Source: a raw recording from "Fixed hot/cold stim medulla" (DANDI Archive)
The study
The authors image the medulla/hindbrain of live larval zebrafish by two-photon microscopy while the water flowing past is warmed and cooled, to ask how its neurons represent hot and cold.

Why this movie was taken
It is one of many. Optical planes were recorded one after another, each during its own run of the same roughly 18 min temperature sequence. This is plane index 13 of fish 91 (6 days post fertilisation, nac -/-; Elavl3-H2B:GCaMP6s), and was not chosen for what it shows. The single grey panel shows H2B:GCaMP6s in neuronal nuclei: each small spot is a nucleus, brighter when its neuron is active. The field can include neighbouring regions. Pixels are 0.893 µm. There are 171 frames, each a 6.3 s average, over 0-1068 s, so faster changes are blurred. Approximate temperatures: about 24.6 °C to 33 s; 19.6 by 80 s; about 24 at 106-138 s; 29.2 at 166-197 s; about 32 at 222-308 s; cooling to 19.4 by 416 s and 18.3 by 499 s; 24-25 at 548-629 s; 31 at 667-741 s; 25.7 by 813 s; 19.0 by 925 s; 27.3 by 1013 s; 25.3 by 1053 s; 27.9 at the end. Contrast is fixed; motion and bleaching are uncorrected, the focal plane can drift, fine speckle is photon noise, and the view may be rotated or mirrored.

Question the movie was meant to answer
Does the fluorescence of nuclei in this plane change with water temperature, and if so, which nuclei and when?

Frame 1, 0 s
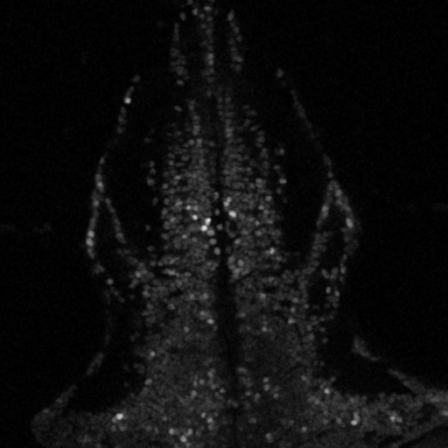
This is the hindbrain of a living larva, its neurons carrying a calcium sensor in the nucleus. The two halves flank a dark midline, with columns of packed nuclei in each; the nucleus-poor bands beside them are probably neuropil or non-neuronal tissue. The narrowing end is probably caudal, toward the spinal cord, and the broad end rostral, though the view may be rotated. The chains of nuclei along the flanks can't be identified from this frame.

When a neuron fires, calcium enters the cell and reaches the nucleus, where GCaMP6s brightens. The nuclear signal rises and decays over seconds, so it reports sustained firing better than single spikes. In other work on larval fish, trigeminal and other somatosensory neurons carry temperature information into the hindbrain, where circuits can encode absolute temperature, its rate of change, or the swimming it provokes. Heating and cooling should help separate these, although temperature can also alter the sensor directly.

At about 24.6 °C, before the first cooling, most nuclei are dim. A few are bright, notably a cluster beside the midline in the mid-medulla and scattered cells in the broad region. These may be tonically active or simply express more sensor, which one frame can't resolve; they provide the baseline for later comparison.

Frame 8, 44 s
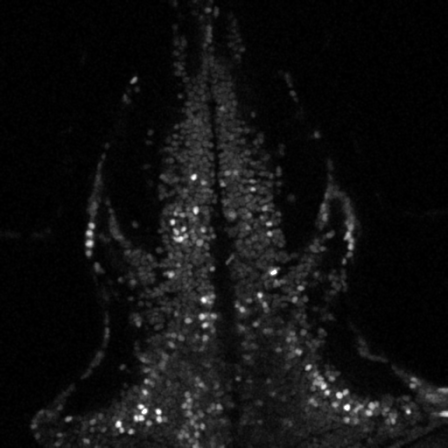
As the water starts to cool, a subset of hindbrain neurons appears to become more active. Between 38 and 44 s, nuclei brighten along the lateral margins of the broad, probably rostral region on both sides, and in small groups flanking the midline just caudal to it, while most neighbours stay dim. Such selectivity argues against a direct temperature effect on the sensor. The rise begins only seconds after cooling starts, with the water still only slightly cooler, so these neurons may respond to falling temperature or small cold steps. Swimming or arousal could also recruit them, and one onset cannot separate these.

Not all the bright cells fit: several, including a strong lateral cell in the mid-medulla, were already bright by 25 s, before cooling.

The first frame is a poor baseline, because the focal plane shifted over the first 25 s and brought different nuclei into view; the vanished midline cluster therefore need not have fallen silent. The plane is steadier from about 25 s, making the later brightening more credible.

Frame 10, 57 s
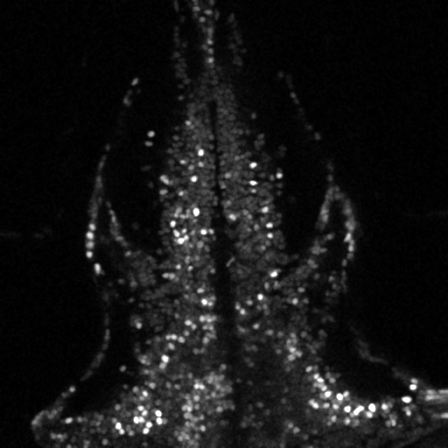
As cooling continues, to about 22 °C, the hindbrain recruits more neurons step by step while the early responders strengthen. By 50 s the rostral lateral margins on both sides are clearly brighter, with more cells joining along them and beside the midline; by 57 s scattered medullary nuclei on both sides, some well caudal, are bright too. The early cells keep their signal, so this looks like sustained firing, not a brief onset burst. Many of the new cells were already visible but dim in the same positions, which favours calcium entry, although the layer also shifts somewhat between 44 and 57 s.

Graded spread from the rostral margins into the medulla could reflect higher cold thresholds in the later cells, integration of the cold input, or a slowly growing arousal signal. Vigorous swimming would be expected to shake the tissue, yet nuclei stay sharp; weaker or attempted swimming cannot be excluded, because tail movement is not recorded here.

A dense rostral group beside the midline also brightens on one side only. A tilted plane and slight drift could explain part of this, so it is weak evidence for lateralised cold coding.

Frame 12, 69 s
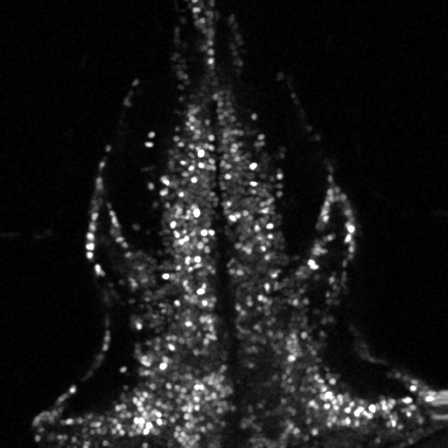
The hindbrain enters a much broader active state as the water nears its first cold trough, at about 21 °C. Recruitment has been building since 44 s and now accelerates: more nuclei brighten at 63 s, then the largest single increase comes at 69 s, when many previously dim nuclei light up on both sides, from the rostral region to the caudal medulla and along the flank chains. The caudal medulla and flank chains come on last, mostly at 69 s, whereas the rostral and mid-medullary cells are spread over the preceding 25 s. That spread fits a range of thresholds or slow build-up of a cold drive; the late surge could add a shared arousal signal. Nuclei stay sharp throughout, so there is no sign of the tissue movement expected from vigorous swimming.

Recruitment remains uneven, and many packed nuclei stay dim. Nearly all the early rostral lateral responders are still as bright as at 50 s or brighter, so their firing is sustained through the ramp.

Some adjacent nuclei swap brightness, suggesting a small focal shift contributes locally. Cooling could also alter the sensor, but such a patchy rise is poorly explained by that.

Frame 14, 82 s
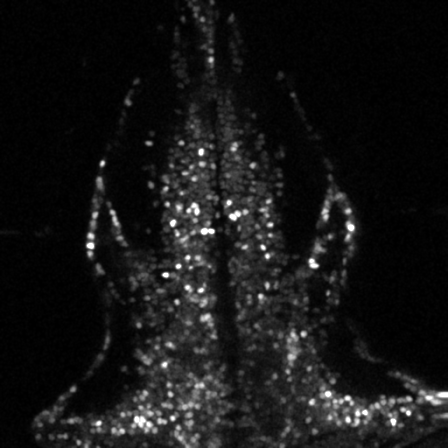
Much of the hindbrain's broad activity subsides just as the water reaches its first trough, about 19.6 °C. Many medullary nuclei that lit up together at 69 s are already slightly dimmer by 75 s, and the caudal medulla has fallen much further by 82 s, with the same nuclei often still visible in place. This decay fits calcium clearing after a brief shared burst, perhaps linked to swimming or arousal, or a drive that weakens as cooling slows. Most of these neurons therefore do not simply signal how cold the water is.

A minority holds on: paired groups flanking the midline in the mid-medulla stay bright, with some cells brightening, as do many rostral lateral cells. They are better candidates for sustained cold coding, though the coming rewarming must test this.

In the rostral region, the one-sided midline group dims while faint nuclei appear across the midline, so a small focal shift probably contributes there.

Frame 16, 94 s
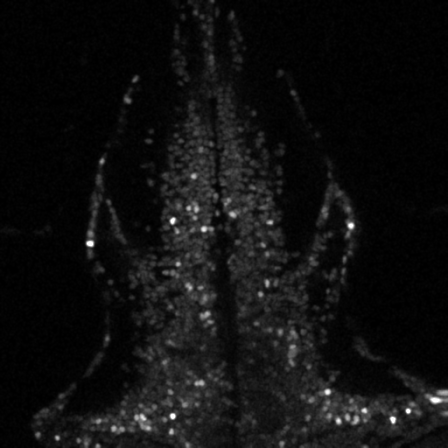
Neural activity falls across the hindbrain as the water rewarms, probably to about 22 °C. Most bright nuclei in the medulla, the rostral region and the flank chains dim by 88 s and again by 94 s. Their dim neighbours stay resolved in place, so this looks like calcium clearing as firing drops rather than a loss of focus. The paired midline groups outlast the caudal medulla, still standing out at 88 s, but most have faded by 94 s, as expected of cold-driven cells once cold is withdrawn.

Yet the hindbrain was more active at a similar temperature during cooling, around 57 s. Slow sensor decay should bias the signal the other way, so many of these neurons probably follow falling temperature, or adapt, rather than report absolute cold. Waning arousal or swimming could also explain it.

A few cells stay bright, including scattered rostral lateral cells, one flank cell on each side and the mid-medullary lateral cell that was bright before cooling; that last one is probably tonically active or rich in sensor.

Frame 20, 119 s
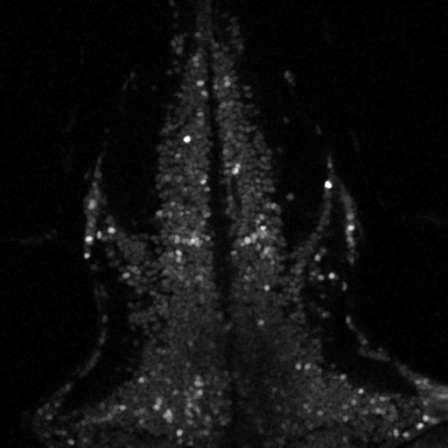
As the water returns to about 24 °C, the larva's brain shifts relative to the focal plane, so most of this change is a different layer of hindbrain rather than cells switching on or off. From about 101 s the separate caudal columns give way to a broader continuous pair, the flank chains change shape and new nuclei appear beside them. Thermal expansion or movement of the fish could cause this; if it is thermal, focus could follow temperature and mimic tuning.

The mid-medullary lateral cell dims by 107 s and is then lost, so its suggested tonic activity cannot be tested. A paired transverse row of nuclei in the mid-medulla is bright from 107 to 119 s. It could be active without cold, or simply express more sensor. A one-sided rostral midline group appears by 107 s and partly fades by 119 s, again ambiguous.

Fewer rostral lateral cells are bright than at 94 s, consistent with waning cold drive but not proof of it. Later responses need a baseline from this new layer.

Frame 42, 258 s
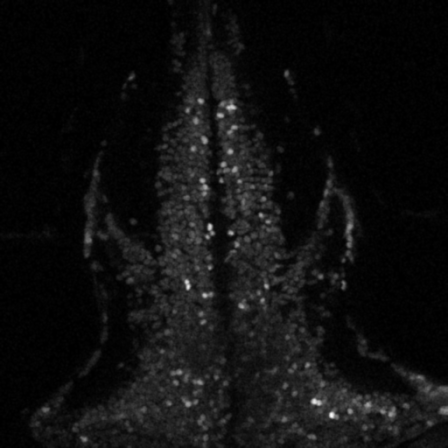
Warming appears to engage its own hindbrain neurons, most strongly while temperature is rising. The layer is stable from 119 to 144 s at about 24 °C, a usable baseline. As warming begins, a dense one-sided rostral group beside the midline flares at 151-157 s and is nearly back to baseline by 163 s; the same layer stays largely in view, so this is probably a brief burst of calcium rather than refocusing. From 157 to 163 s, as the water nears 29 °C, a lateral arc on one side of the mid-medulla, a small group across the midline and a rostral lateral trio brighten.

By 188 s, at a steady 29 °C, the last two groups have dimmed, but the layer has changed too, so adaptation is unproven. During the next rise the tissue is blurred at 207 s, as if the larva moved; by 214 s the arc and midline positions are bright again amid a broad bilateral increase, which peaks at 226 s, just after the ramp ends, and is much reduced by 258 s at about 32 °C.

This pattern favours responses to warming, or adapting ones, over absolute heat. Movement at the start of the second rise makes a swimming-linked burst a serious alternative for the broad increase. A few arc and midline nuclei remain bright.

Focus keeps shifting: the transverse row disappears, so cells bright only at 258 s may be newly in view.

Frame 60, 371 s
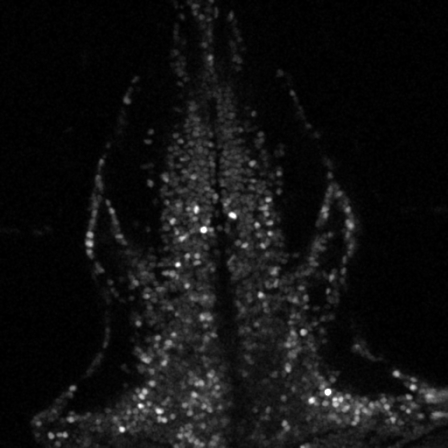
Cooling recruits rostral lateral neurons again, well before the water is cold. On the hot plateau near 32 °C, the bright caudal midline nuclei of 258 s have mostly faded by 276 s, and until 314 s only small groups vary, supporting adaptation or transient activity rather than broad, sustained heat coding. Cooling starts at about 308 s. Nuclei along the rostral margins begin to brighten by 320 s and are clearly up by 327-333 s, with the water still near 29 °C, on both sides though more obviously on one. The layer is essentially unchanged between 314 and 333 s, so this is probably real calcium entry. Responding in water warmer than baseline favours detection of falling temperature, or of cooling relative to an adapted state, over absolute cold, though arousal or swimming remains possible.

Later changes are less certain. From about 346 s the focus moves back toward the layer seen just before the first cooling, so the scattered medullary cells that join by 352 s, near 27 °C, could be partly refocusing. By 371 s the caudal columns separate and the flank chains thin, another step toward the first-cooling layer. Denser rostral activity on both sides fits growing recruitment, but the medulla as a whole is only a little brighter and its new bright cells may simply be newly in view.

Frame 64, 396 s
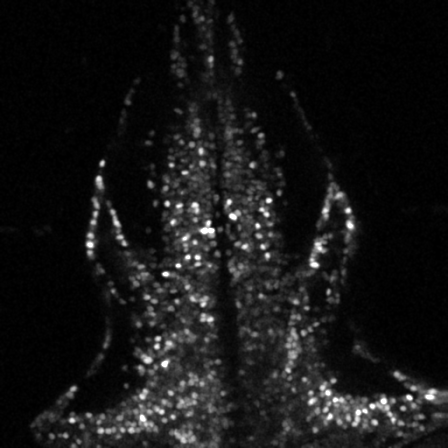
A second, broader wave of activity joins the early rostral lateral response as the water cools from about 25 to 22 °C. Recruitment is gradual through 383 s, with a few medullary nuclei beside the midline brightening. By 390 s the flank chains and more medullary nuclei rise, and by 396 s many nuclei on both sides are bright, from the rostral margins to the caudal medulla. Many were already visible but dim in the same places, favouring calcium entry.

The step resembles those at 57-69 s, at similar temperatures. Yet this cooling began near 32 °C and took about twice as long to get here at a similar rate, so rate or time since onset alone predicts it poorly. Many of these neurons may need water that is both cold and falling; cold-triggered swimming or arousal could also recruit them.

A few isolated rostral cells dim meanwhile, so recruitment is selective. Caudal texture changes slightly at 396 s, so some new nuclei may reflect focus, which could itself return with temperature.

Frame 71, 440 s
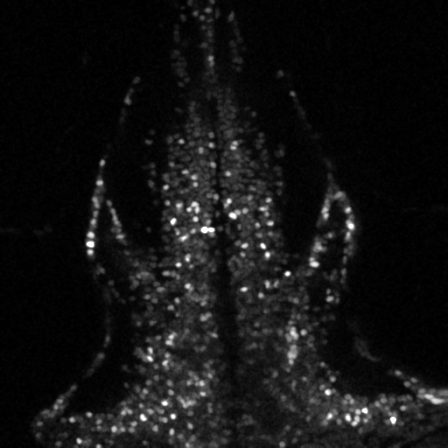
The broad cold-evoked activity peaks and then fades while the water is still cold and drifting colder. Nuclei in the medulla, rostral region and flank chains stay bright through about 408 s, as the fast cooling nears its end. By 415 s many begin to dim, and the fall continues gradually to 440 s at about 19 °C, deepest in the caudal medulla and along the rostral lateral margins. With no rewarming yet, this argues against simple absolute-cold coding in most of these cells. They probably follow the cooling rate or adapt, although fading arousal or swimming would look similar.

Mid-medullary groups flanking the midline stay bright on both sides, as at 82 s. Their earlier fading on rewarming and this longer persistence make them the best candidates for sustained cold signalling.

A small focal shift around 415 s probably explains some local swaps: a short oblique row of rostral nuclei fades and an isolated lateral nucleus appears. The many nuclei that dim in place favour a real fall in calcium.

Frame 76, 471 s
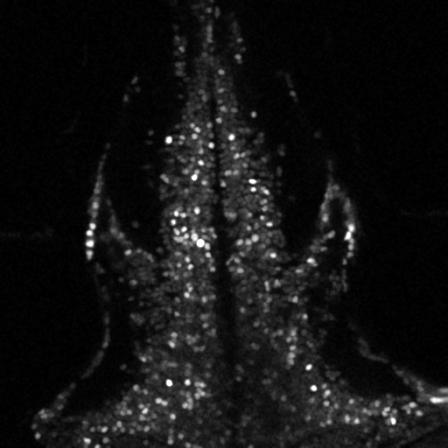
Much of this change probably reflects the brain drifting through the focal plane rather than a new response, since the water only creeps down from about 19 °C. Nuclei are gradually exchanged from 452 s, and by 471 s the view matches the layer seen just before and early in the first cooling, with the caudal columns closed up again. That layer was in focus at about 23-25 °C and is now in focus below 19 °C, so focus does not simply follow temperature, as I had suggested; tissue that shifts when temperature changes and then slowly relaxes would fit better.

The mid-medullary candidates for sustained cold signalling become harder to follow. On one side, the bright cells beside the midline fade by about 459 s, while a cluster on the other stays active, though its membership partly changes. One of its nuclei is visible by 459 s and brightens in place through 471 s; this could be calcium entry or its centre coming into focus. The rostral lateral margins dim a little further, consistent with adaptation, but drift prevents a firm conclusion.

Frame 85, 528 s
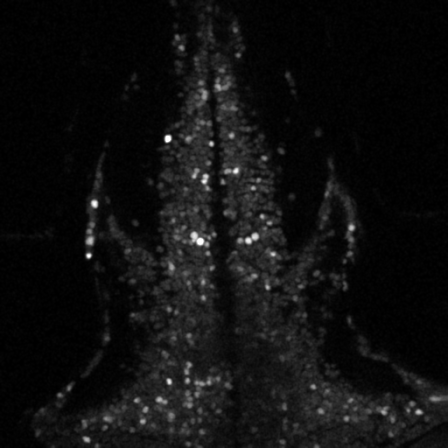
Rewarming from about 18.3 °C withdraws the drive to most neurons still active in the cold, leaving a small bilateral medullary group as the brightest survivor. From 471 to 496 s the layer is fairly steady and many nuclei stay bright, with the medulla as a whole brightening slightly, so some activity does persist in cold water. Rewarming starts at about 499 s. The signal slips at 509 s, when the water has warmed by only about 1 °C, and is far lower by 528 s, near 22 °C, in the medulla, rostral region and flank chains. Falling so soon after the cold is lifted is what sustained cold cells should do, although changed caudal texture at 528 s suggests focus contributes.

The paired transverse row in the mid-medulla follows a similar course but never goes dark. Its nuclei, already visible at 471 s, brighten in place by 484 s, are brightest around 496-503 s and then lose a third to a half of their signal by 528 s, still standing out from their neighbours. The row therefore probably combines a high baseline, from tonic firing or rich sensor, with a slow cold response, though small depth changes could mimic the rise and fall.

A one-sided rostral midline group shows again at 528 s, as during the first rewarming; response and refocusing remain inseparable.

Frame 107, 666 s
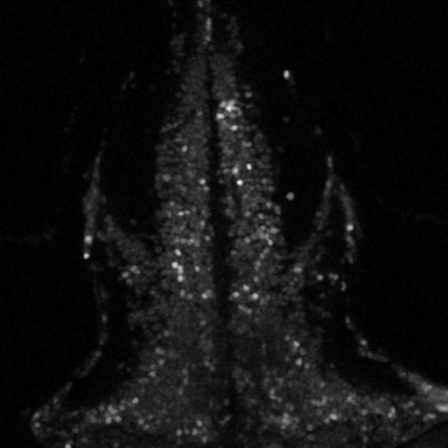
Warming from about 25 °C toward 31 °C again appears to recruit its own set of neurons. At 641 s, about 27 °C, the medulla is mostly dim, with a few nuclei bright beside the midline. By 660-666 s more have brightened: a dense one-sided group beside the caudal midline, a short lateral chain in the mid-medulla and a bilateral group just rostral to it. Much of the surrounding texture persists, so some of this is probably calcium entry, and it recalls the first warming. The water has only just reached 31 °C, however, so rate and heat cannot yet be separated.

Before that, at a steady 24–25 °C, most changes probably reflect focus. The nuclei are exchanged by 553 s, tissue is blurred by movement at about 559 s, and by 622 s a layer close to that of the late cold plateau has returned. The transverse row is bright in all these views, so it does not need cold and is probably tonically active or sensor-rich. It dims in place from 628 s, as warming begins, and has mostly faded by 641 s. The layer changes only slightly at first and more later, so suppression by warmth is possible but not shown.

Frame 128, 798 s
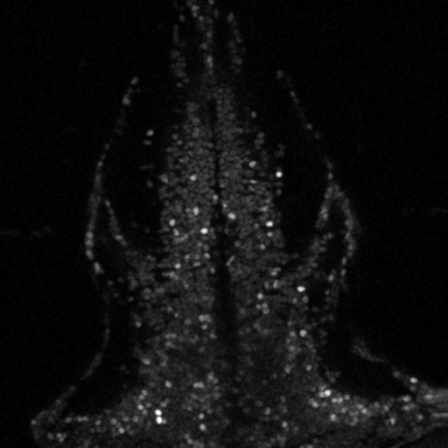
Most of the hindbrain neurons recruited by warming stop firing strongly once heating ends, although the water stays near 31 °C. The short lateral chain and the bilateral group rostral to it dim by 691 s, while surrounding nuclei stay resolved. This repeats the first hot plateau and favours responses to warming, or adapting ones, over absolute heat, though waning arousal would look similar. The one-sided caudal midline group is an exception: it weakens but persists through 754 s, so it may carry some sustained heat signal or simply express more sensor.

Cooling then appears to engage the rostral lateral margins a third time. A few cells there were already active on the plateau, but by 779 s, near 28 °C, more brighten on one side, with scattered medullary nuclei; at least one lateral medullary cell brightens further in place by 798 s. The layer starts changing at 779 s and is clearly different by 798 s, so the caudal midline group's disappearance and many of the new bright cells, including a rostral pair on the other side, could be refocusing.

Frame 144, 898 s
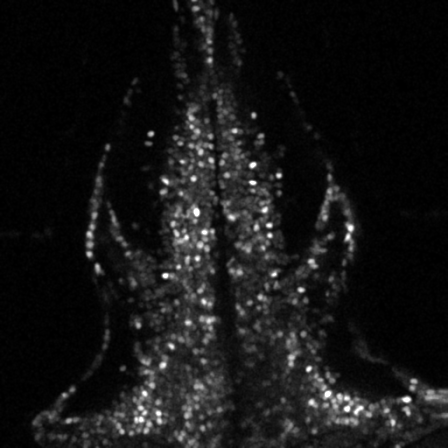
A third cooling draws out the same order of response, with rostral lateral neurons first and much of the hindbrain afterwards. Between 798 and 829 s many bright rostral lateral and medullary cells fade, as the first fast cooling ends near 25.7 °C at about 813 s and gives way to a slow drift; cells that follow falling temperature should do this. A few midline-flanking medullary nuclei brighten by 848 s. Clusters along both rostral margins brighten from 861-867 s, while the water is still only drifting down through about 24.5 °C, and strengthen once fast cooling resumes at about 873 s. The broad rise is under way by 898 s, when many nuclei on both sides, reaching well caudally, and the flank chains brighten together in water near 22 °C, close to where the earlier broad rises happened.

Many of these nuclei were dim but visible in the same places, favouring calcium entry. Some isolated lateral medullary cells seen at 798 s vanish, then return at 898 s, so refocusing probably contributes there.

Recurrence across three coolings strengthens the link to cold, and argues against chance arousal. Nuclei stay sharp during the rise, so vigorous swimming each time is not apparent, though weak or attempted swimming could be hidden. Whether this wave fades before rewarming remains to be tested.

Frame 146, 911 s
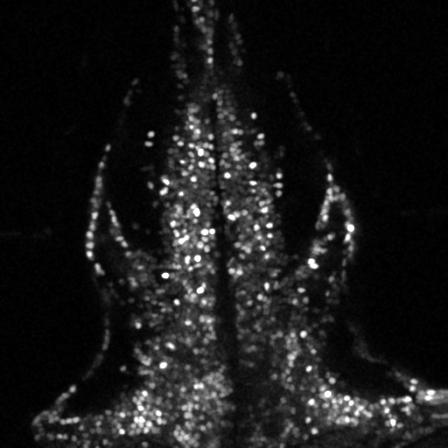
The broad cold-evoked wave grows and spreads as the water cools from about 22 to 20.4 °C. Between 898 and 905 s most responding nuclei brighten together, in the medulla, the rostral margins and the flank chains, and they hold or rise a little further by 911 s. Mid-medullary groups flanking the midline are among the brightest, more strongly on one side. Many of these nuclei were already visible but dim at 898 s and the layer hardly moves, so calcium entry is likely. They lie where the candidates for sustained cold signalling did, though matching individual cells across layers is uncertain. The caudal medulla is bright too, but already levels off by 911 s. Continuing cooling, or arousal, could maintain this activity; only the coming trough can separate falling temperature from absolute cold.

The steepest rise belongs to the one-sided rostral midline group, which grows denser from 905 s. With the layer this steady, and with the same side brightening in the earlier cold waves, it is probably a real cold-linked increase; a tilted plane could hide its partner across the midline.

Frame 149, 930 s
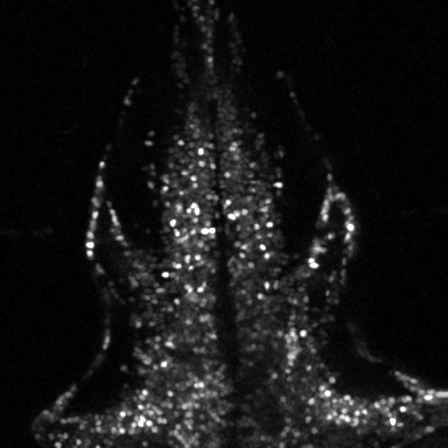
Most of the third cold-evoked wave peaks and then collapses as the water reaches its cold trough, near 19 °C. The wave is at its height at 911-917 s, with only the caudal medulla already slightly dimmer at 917 s. The fall is steep through 924 and 930 s: caudal medullary nuclei drop to about 40% of their 911 s signal, mid-medullary and rostral lateral nuclei to about 70%, and the flank chains barely change. Nuclei mostly stay resolved in place, which fits calcium clearing. The decline begins as cooling ends, before any rewarming, as in the first two coolings. Three repeats strengthen the case that these neurons follow falling temperature or adapt, though arousal that wanes each time would look the same.

Flank-chain cells and mid-medullary groups flanking the midline outlast the caudal medulla, with several nuclei still bright on both sides. Their persistence supports a longer-lasting cold signal, but slow decay from a stronger response is possible, and rewarming must test it. One lateral medullary nucleus brightens in place while its neighbours fade, so the decline is not uniform. Slight nuclear exchange rostrally suggests minor refocusing.

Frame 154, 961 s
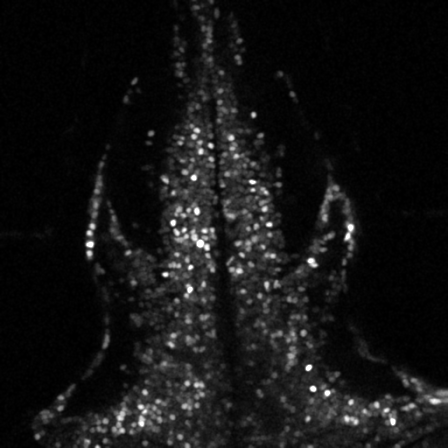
With the water held in the cold trough near 18.5 °C, the fading wave levels off and part of the hindbrain settles into sustained or slowly rising activity. Through 942 s many rostral lateral nuclei keep dimming in place on both sides. No rewarming has begun, so this is adaptation or loss of a cooling-rate signal, not withdrawal of cold. The mid-medullary groups flanking the midline decline more slowly and the flank chains keep about half their peak signal, so some neurons probably report steady cold.

From 949 to 961 s the medulla brightens again slightly. A one-sided lateral cluster in the mid-medulla, a small group beside the midline just rostral to it and two isolated rostral lateral cells all brighten while temperature is nearly constant, so they cannot be signalling warming. A slow response to prolonged cold would fit, and the second cold plateau showed a similar late rise. The layer also moves gradually over these frames, back toward the one seen late in that second plateau, with the caudal columns filling in, so newly focused cells must account for part of the gain, especially in the caudal medulla. The persistence of activity is safer than its rise.

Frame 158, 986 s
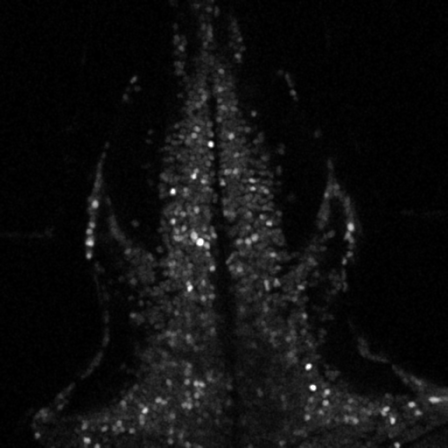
The neurons still active in the cold switch off as soon as rewarming starts. Activity holds through 967 s at about 18.4 °C, begins to slip at 974 s as the water starts to warm, and falls steeply by 986 s, when it has reached only about 20 °C. By then nuclei in the mid-medulla and rostral margins have lost about half their 967 s signal and those in the flank chains nearly two thirds. Most nuclei stay resolved through 974 s and the layer shifts only moderately after that, so this is the cleanest rewarming test so far. It fits withdrawal of a drive that was sustained in the cold, or inhibition by the first warming; waning arousal is less likely, because the fall tracks the onset of warming after about 20 s of steady activity.

The one-sided lateral cluster also fades, consistent with residual cold activity.

A few neurons go the other way: one lateral medullary nucleus brightens in place by 974 s, and one beside the midline by 986 s. These are possible warming responders, but single cells seen once could be spontaneous. Two isolated rostral lateral cells and a large midline-flanking medullary nucleus stay bright, as does a transverse row resembling the earlier one, consistent with tonic activity or high sensor expression.

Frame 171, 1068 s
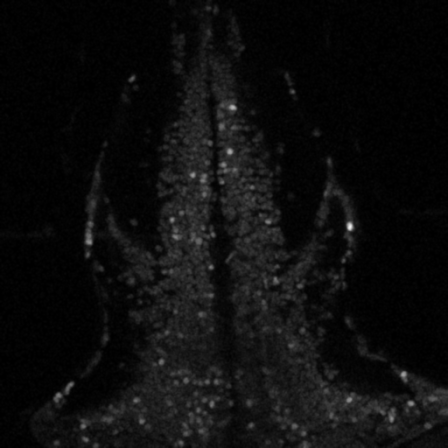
Fast heating is accompanied by a brief burst of hindbrain activity and by movement. At 999 s, near 24 °C, many medullary nuclei are bright, especially on one side. Nuclei are already slightly blurred then and are strongly smeared at 1011 s, so the larva probably moved, and swimming or arousal may drive part of the burst. It has largely passed by 1018 s, while the water stays near 27 °C, so it was not a signal of temperature level.

A short cooling from about 27 to 25 °C then brings out the rostral lateral neurons once more: nuclei along both margins roughly double between 1024 and 1043 s and have lost about half of that signal by 1055 s, when warming resumes. The caudal medulla does not follow, as expected if the broad wave needs colder water. The layer drifts during this time, so refocusing adds to the change.

The focus keeps moving: 1055 s resembles the layer of about 610-620 s and 1068 s that of about 640 s. The isolated rostral lateral cells and large midline-flanking nucleus are dim at 1068 s, but with a different depth in view this says little about them. Two caudal midline nuclei are bright during the last warming, but could be newly in focus.

Overall, repeated recruitment during cooling is the strongest temperature-linked response here, with a smaller sustained cold component; warming responses and sustained heat coding remain tentative.

